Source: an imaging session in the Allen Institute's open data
# Gratings push a resting visual cortex into a 5 Hz rhythm, and its deep cells go quiet

This mouse was meant to run. The session was built to ask what visual cortex does when the world fails to move as the animal's own steps predict. But the mouse mostly sat still, and its cortex showed something else.

Under changing gratings, two visual areas moved back and forth between steady activity and a shared pulsing at about 4 to 5 Hz. During the strongest pulsing, deep cells lost more than half of their activity. A picture change lasting a third of a second could tip the circuit into a quiet, rhythmic condition for two seconds. When the mouse stirred, the rhythm faded and the deep cells came back. Through these swings, the population went on reporting accurately which way a grating moved.

## The circuit and the experiment

Primary visual cortex (V1) receives the eye's signals through the thalamus and passes them to higher areas, including its neighbour, the lateromedial area (LM). In both areas, upper-layer cells talk mainly to other cortex, while deep cells also send output to the thalamus, midbrain and brainstem.

The recording followed 2,236 neurons for 72 minutes in one four-month-old male mouse, 1,230 in V1 and 1,006 in LM. The two patches looked at overlapping regions near the centre of the screen. Excitatory and inhibitory neurons alike carried a fast calcium sensor, jGCaMP8s, tethered to ribosomes to concentrate it in cell bodies. Activity is given as percentage change in fluorescence (ΔF/F), or as the rate of calcium events weighted by their size, a rough stand-in for firing.

Each area was imaged at about 60, 200, 320 and 410 µm. The shallowest level already held many cell bodies, so the true depths may be greater. I call the first two depths upper and the last two deep. The deep cells probably include layer 5, but no anatomy confirms this.

This was the first session of the protocol, with no task or reward. For 26 minutes the running wheel controlled the position of a striped grating. Now and then the grating halted, vanished, or rotated by 45° or 90° and drifted, each for 0.35 s. The mouse exceeded 5 cm/s for only 1% of this period, and the grating stood practically still for 85% of it.

Other periods showed gratings in a regular series, in a rapid series without gaps, and at irregular intervals. There was also a playback of prerecorded grating motion, a noise film and a set of small patches. Pupil size served as the index of arousal.

## Most cells in both areas share one rhythm

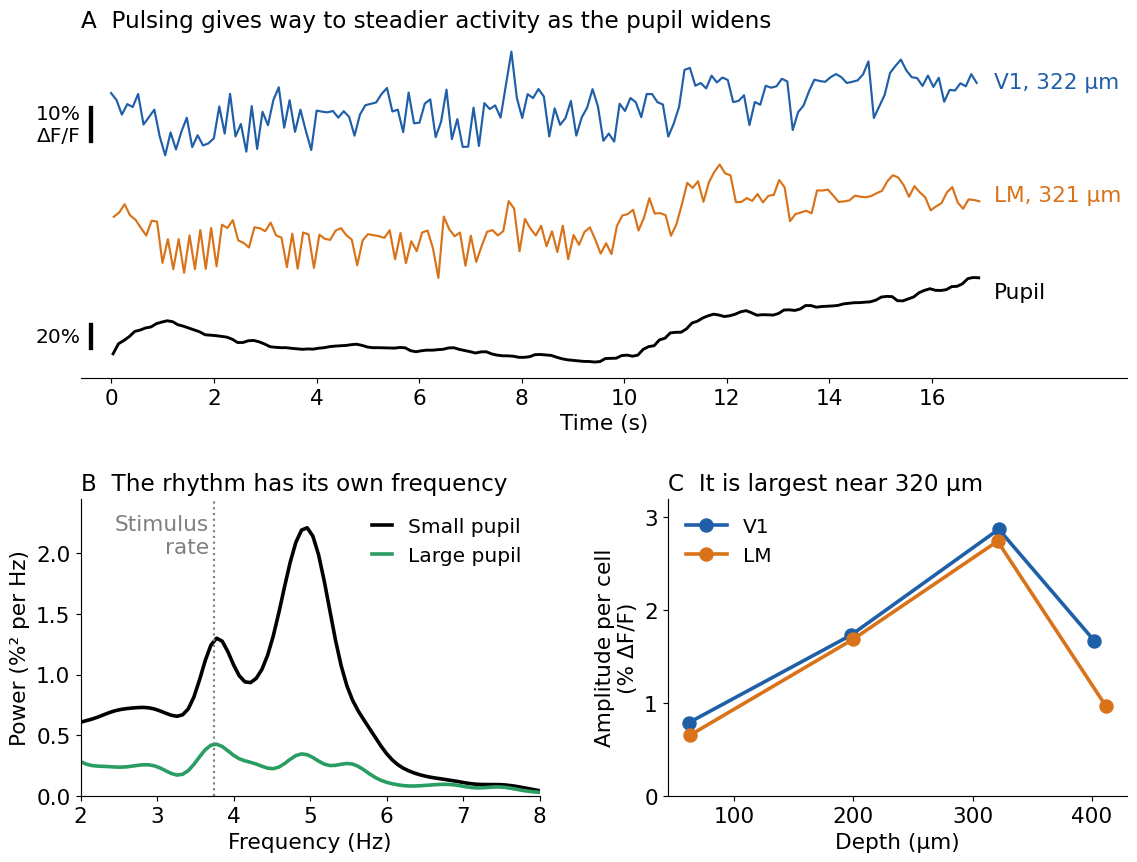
The rhythm was clearest during the rapid series. The gratings changed 3.75 times a second, yet the population pulsed most strongly at 5.0 Hz (panel B). Each cell was sampled only 9.5 times a second, so this frequency rests on combining cells imaged at staggered moments. Taking away the average response to each grating removed most of the power at the stimulus rate but left 82% of the power near 5 Hz.

Rest alone was not enough. In front of the standing grating, even with a small pupil, the population showed no 5 Hz peak and had only a sixth as much power in that band. The stimuli seem to excite a resonance whose pace the circuit sets.

In the rapid series, 83% of cells followed the rhythm as measured in other cells, or 57% when all the fluorescence of the surrounding tissue was subtracted. Of the followers, 96% peaked within 25 ms of the population, and V1 and LM were on average within about 5 ms of each other. The two areas had nearly the same depth profile (panel C). A typical cell swung by 0.7–0.8% ΔF/F at 60 µm, 1.7% at 200 µm and 2.7–2.9% at 320 µm. At the greatest depth the swing was no larger than at 200 µm.

Arousal opposed the rhythm. Its power was five times greater with a small pupil than with a large one. Power in this band was two to five times greater with a small pupil in every one of the session's eight stimulus periods. Slower fluctuations grew too, however, and only the rapid series gave a sharp peak at 5 Hz.

Strong pulsing meant less activity overall, as the chosen example in panel A shows. In the most rhythmic quarter of moments in the rapid series, the event rate of deep cells was 63% lower than in the least rhythmic quarter. Upper cells lost only 24%. With wheel movements left out, the losses were 57% and 14%. Unexpectedly, the shallowest LM cells went the other way, and their event rate rose by about half.

Breathing or other brain motion could also make fluorescence pulse, but that explanation fits poorly. Motion should brighten some cells and dim others, whereas these cells rose together. The swing was larger in the more active cells, and in 92% of cells it was larger in the cell body than in the surrounding tissue. It also depended on what was on the screen, and shrank when the mouse moved.

Electrical recordings have described a 3–5 Hz oscillation in mouse V1 that is evoked by visual stimuli and reduces visual responses (Einstein and colleagues, 2017). It has been tied to the loop between thalamus and cortex (Nestvogel and McCormick, 2022), although other work stresses changes in cortical synapses after visual experience (Gao and colleagues, 2021). This is probably the same phenomenon. One difference is that Einstein and colleagues found it about equally often at high and low arousal. A shared thalamic pacemaker would explain the close timing of V1 and LM, but the thalamus was not recorded.

## A brief change leaves a two-second lull

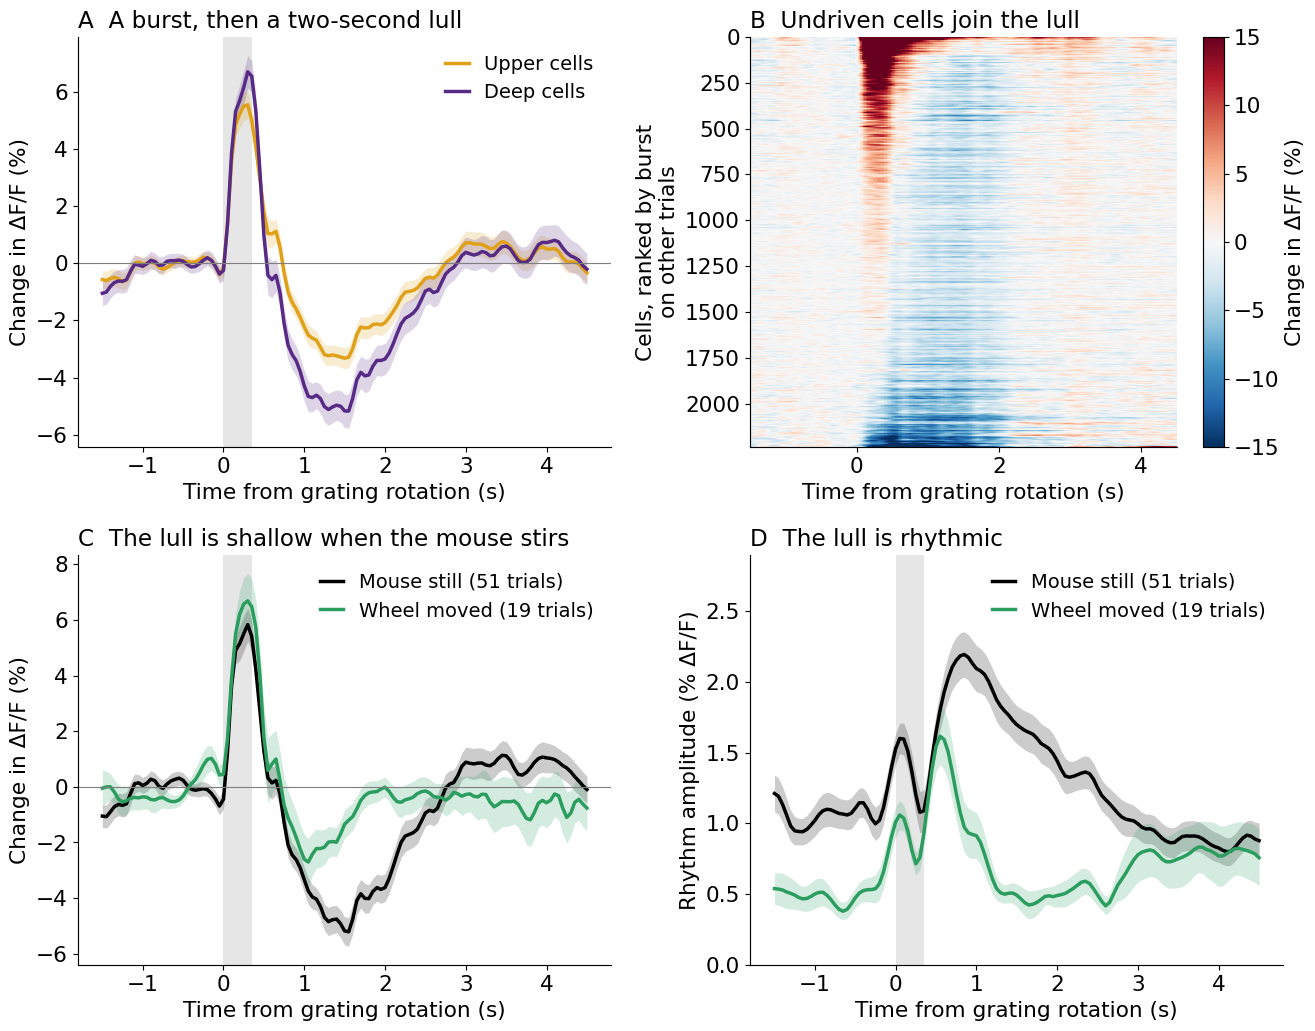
When the standing grating rotated (grey bars), cells began to respond within about 50–75 ms, and the population peaked at 0.3 s. Activity then fell below its starting level at 0.75 s, reached its low point at 1.5 s and recovered at about 2.8 s (panel A). The lull lasted roughly six times as long as the event that caused it.

Between one and two seconds after a rotation, 56% of cells were significantly suppressed (34% with all surrounding fluorescence subtracted) and only 2% were still raised. Randomly chosen moments gave essentially no suppressed cells. The event rate fell by 32%, and the population dipped on 60 of 70 rotations. Suppression was most widespread in deep V1, at 66–72% of cells, although deep and upper cells lost a similar share of their events. The lull was as large late in the period as early.

The cells were not simply tired from their burst. Those that the rotation did not excite fell by about 5% ΔF/F, more than the population average of 3.5% (panel B). The suppression must therefore reach them through their inputs.

The lull was also rhythmic. The amplitude of fast population fluctuations rose by about 70%, with a broad peak near 4 Hz, although the screen was by then usually motionless again. Trials with stronger pulsing sank to lower activity (correlation −0.55).

On the 19 trials in which the mouse moved the wheel, the burst was intact but the pulsing died away quickly. The lull was only 1.4% ΔF/F, against 4.3% on the 51 still trials (panels C and D). Among still trials, pupil size did not predict its depth. Because the wheel also moved the grating, either the mouse's stirring or the visual motion could have cut the lull short.

Not every change had this effect. A brief disappearance of the grating left a lull half as deep. The 16 rotations during playback, when the grating was already moving, left no reliable lull.

My reading is that a still scene lets the circuit settle into sustained firing, and a sudden volley then recruits enough inhibition to start a bout of oscillation. That inhibition could be cortical or thalamic. Either way, the most widespread consequence of a sudden rotation in this resting animal was a fall in activity.

## Some cells recover whenever the screen is left blank

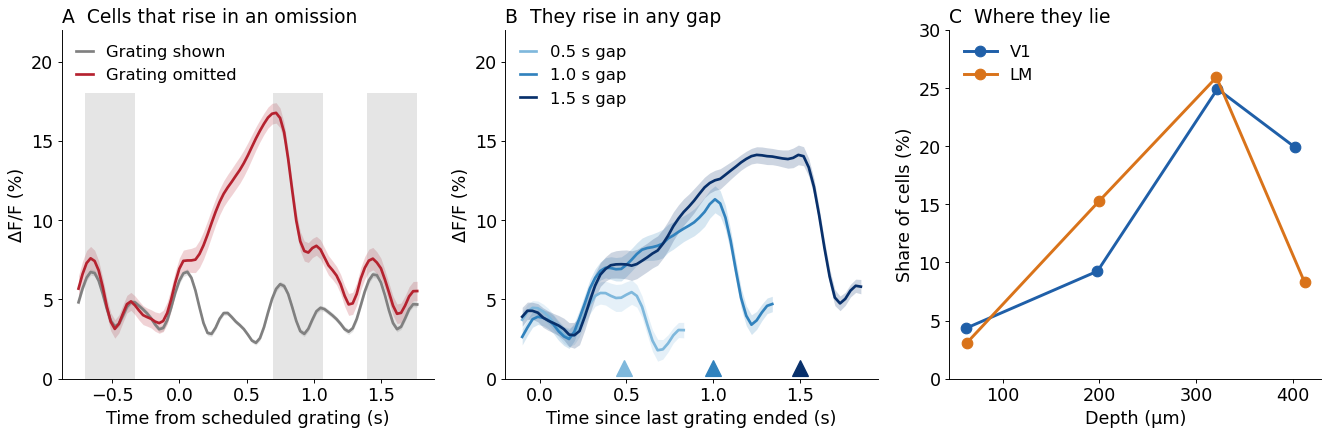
In the regular series a grating came every 0.7 s, and occasionally one was left out. A group of 311 cells, 14% of the population, climbed during these omissions (panel A). They made up a quarter of the cells at 320 µm in both areas, but only 3–4% at 60 µm (panel C). Of the 311, 283 still qualified when all the fluorescence of the surrounding tissue was subtracted.

Such cells look like detectors of a broken expectation. However, they did much the same in the irregular series, where no particular moment was due a grating (panel B; triangles mark the next grating). They climbed from about 3% to 14% ΔF/F over the first 1.2 s of grey screen and then levelled off. The next grating knocked them down within a quarter of a second.

Over a matched interval, on trials not used to pick the cells, the rise was about 10% ΔF/F in true omissions and 6% in irregular gaps. Expectation, or the different gratings in the two series, may contribute the difference, but about two-thirds of the climb appears to need only time since the last stimulus. Spike recordings in trained mice point the same way: visual cortical neurons ramp through an omitted image without marking its due time (Nitzan and Buzsáki, 2025).

These same cells sank twice as far as others in the lull after a rotation, by 6.5% against 3.0% ΔF/F, but mainly because they had further to fall. They were 1.7 times as active in front of the standing grating, and lost the same share of their events as other cells, just under a third. They are probably neurons that fire steadily when left alone, so that any release from suppression shows clearly in them. The omission response and the recovery from the lull may be two views of that one slow release. The recording cannot say whether these cells are excitatory or inhibitory.

## Mismatch-like responses appear without running

Rotations of the standing grating excited 24% of cells at 45° and 40% at 90°. Cells that preferred the new direction responded by about 27% ΔF/F, compared with 11–18% for the same gratings in the regular series. They responded just as strongly, by 27–30%, during playback, when the wheel controlled nothing. Rarity, or relief from adaptation to a crowded series, could be enough to explain the enhancement.

The 35 halts of the wheel-controlled grating excited no cell significantly. That is expected, because none came while the mouse was running and there was almost no motion to stop. In contrast, the eight halts during playback raised mean activity by 3.6% ΔF/F, with an increase on seven of them, while the mouse was motionless.

Stopping visual motion can thus excite this circuit without any running to contradict. This agrees with evidence that ordinary selectivity for visual features can produce mismatch-like signals (Muzzu and Saleem, 2021). Eight trials are few, however, and the session cannot test whether running adds a true prediction error.

## Deep cells rise when the mouse stirs, and upper ones dip slightly

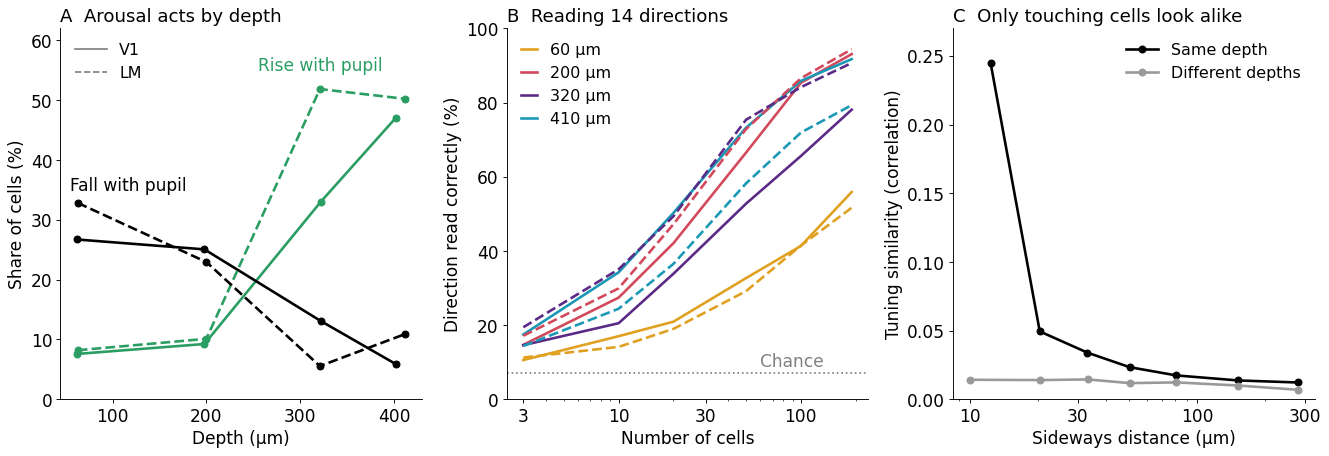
The relation to pupil size reversed between 200 and 320 µm in both areas (panel A; V1 solid, LM dashed). Among deep cells, 44% became more active as the pupil widened and 9% less active. Among upper cells, 9% became more active and 26% less. Individual correlations were modest, averaging +0.09 for deep cells and −0.03 for upper cells. Even so, 100 deep cells predicted 49% of the variance in pupil size in held-out stretches, against about a third for 100 upper cells.

The deep increase belonged to the episodes in which the mouse shuffled or stepped. With those episodes and the surrounding three seconds left out, the deep cells' average correlation fell to zero. The upper cells' stayed slightly negative, at −0.05. Movement and strong arousal cannot be separated here.

This shared state bound the deep cells of the two areas together. A deep V1 cell and a deep LM cell fluctuated together from trial to trial with a mean correlation of 0.10. A deep and an upper cell within one area reached only 0.05–0.06. Once pupil and wheel movement were accounted for, both figures were about 0.04–0.05. Common input that tracks behaviour is therefore a more likely cause than direct wiring between the deep layers. Part of the lift in deep cells may simply be the end of the rhythmic state in which they are quiet.

## The direction code survives the changes of state

Despite these swings, the cells carried a precise message. A linear readout identified which of 14 directions had been shown in the regular series on 52% of held-out trials from 30 randomly chosen cells. It reached 81% from 100 cells and 98% from 500. Chance was 7%.

Depth mattered more than area (panel B). One hundred cells at 60 µm gave only 41% in either V1 or LM, while 100 cells at any other depth gave 66–86%. The shallowest cells may fire more sparsely, or prefer stimuli other than full-screen gratings. Differences in signal strength between depths could also contribute.

The rhythm cost surprisingly little. Accuracy from 100 cells fell from 87% on the least rhythmic quarter of trials to 75% on the most rhythmic. From 500 cells it fell only from 99% to 96%. Pulsing just before a grating made no difference, and a large pupil brought no advantage. The likely reason is that the rhythm moves most cells the same way, whereas direction is carried by differences between cells.

## Preferences are stable and finely mixed

The regular series was shown before and after the 26 minutes of standing grating. Of 1,319 cells tuned to direction the first time, 86% kept their preferred orientation to within 22.5°, against 39% by chance. Their two tuning curves had a median correlation of 0.82. Both series used the same order of gratings, which may flatter this agreement a little.

A cell's position said almost nothing about its preference (panel C). Tuning curves of cells 25–40 µm apart correlated at 0.034, compared with 0.013 beyond 100 µm. Even that small excess may be shared light, because it fell to chance when all surrounding fluorescence was subtracted. Touching cells reached 0.25, where shared light is a likely contributor. Cells stacked above one another at different depths were no more alike than distant cells.

This fits the known salt-and-pepper layout of mouse visual cortex, though it neither confirms nor excludes the weak local clustering found by Ringach and colleagues (2016). Preference is presumably set by each cell's particular inputs, while the rhythm and arousal arrive through inputs that whole sheets of cells share.

## What this suggests

In this one mouse, the deep cells of V1 and LM were where most things converged. They lost the most activity during the rhythm and rose with movement. Those near 320 µm also carried the largest rhythm and most often climbed through blank screens. The population's direction signals remained readable throughout.

My guess is that a single switch between steady and oscillating operation in the loop through the thalamus accounts for much of this. Visual transients would push it one way, and movement or arousal the other. If so, recording the visual thalamus during the same rotations should reveal about two seconds of rhythmic bursting, and rousing the animal should cut those bursts short even when the screen stays still.

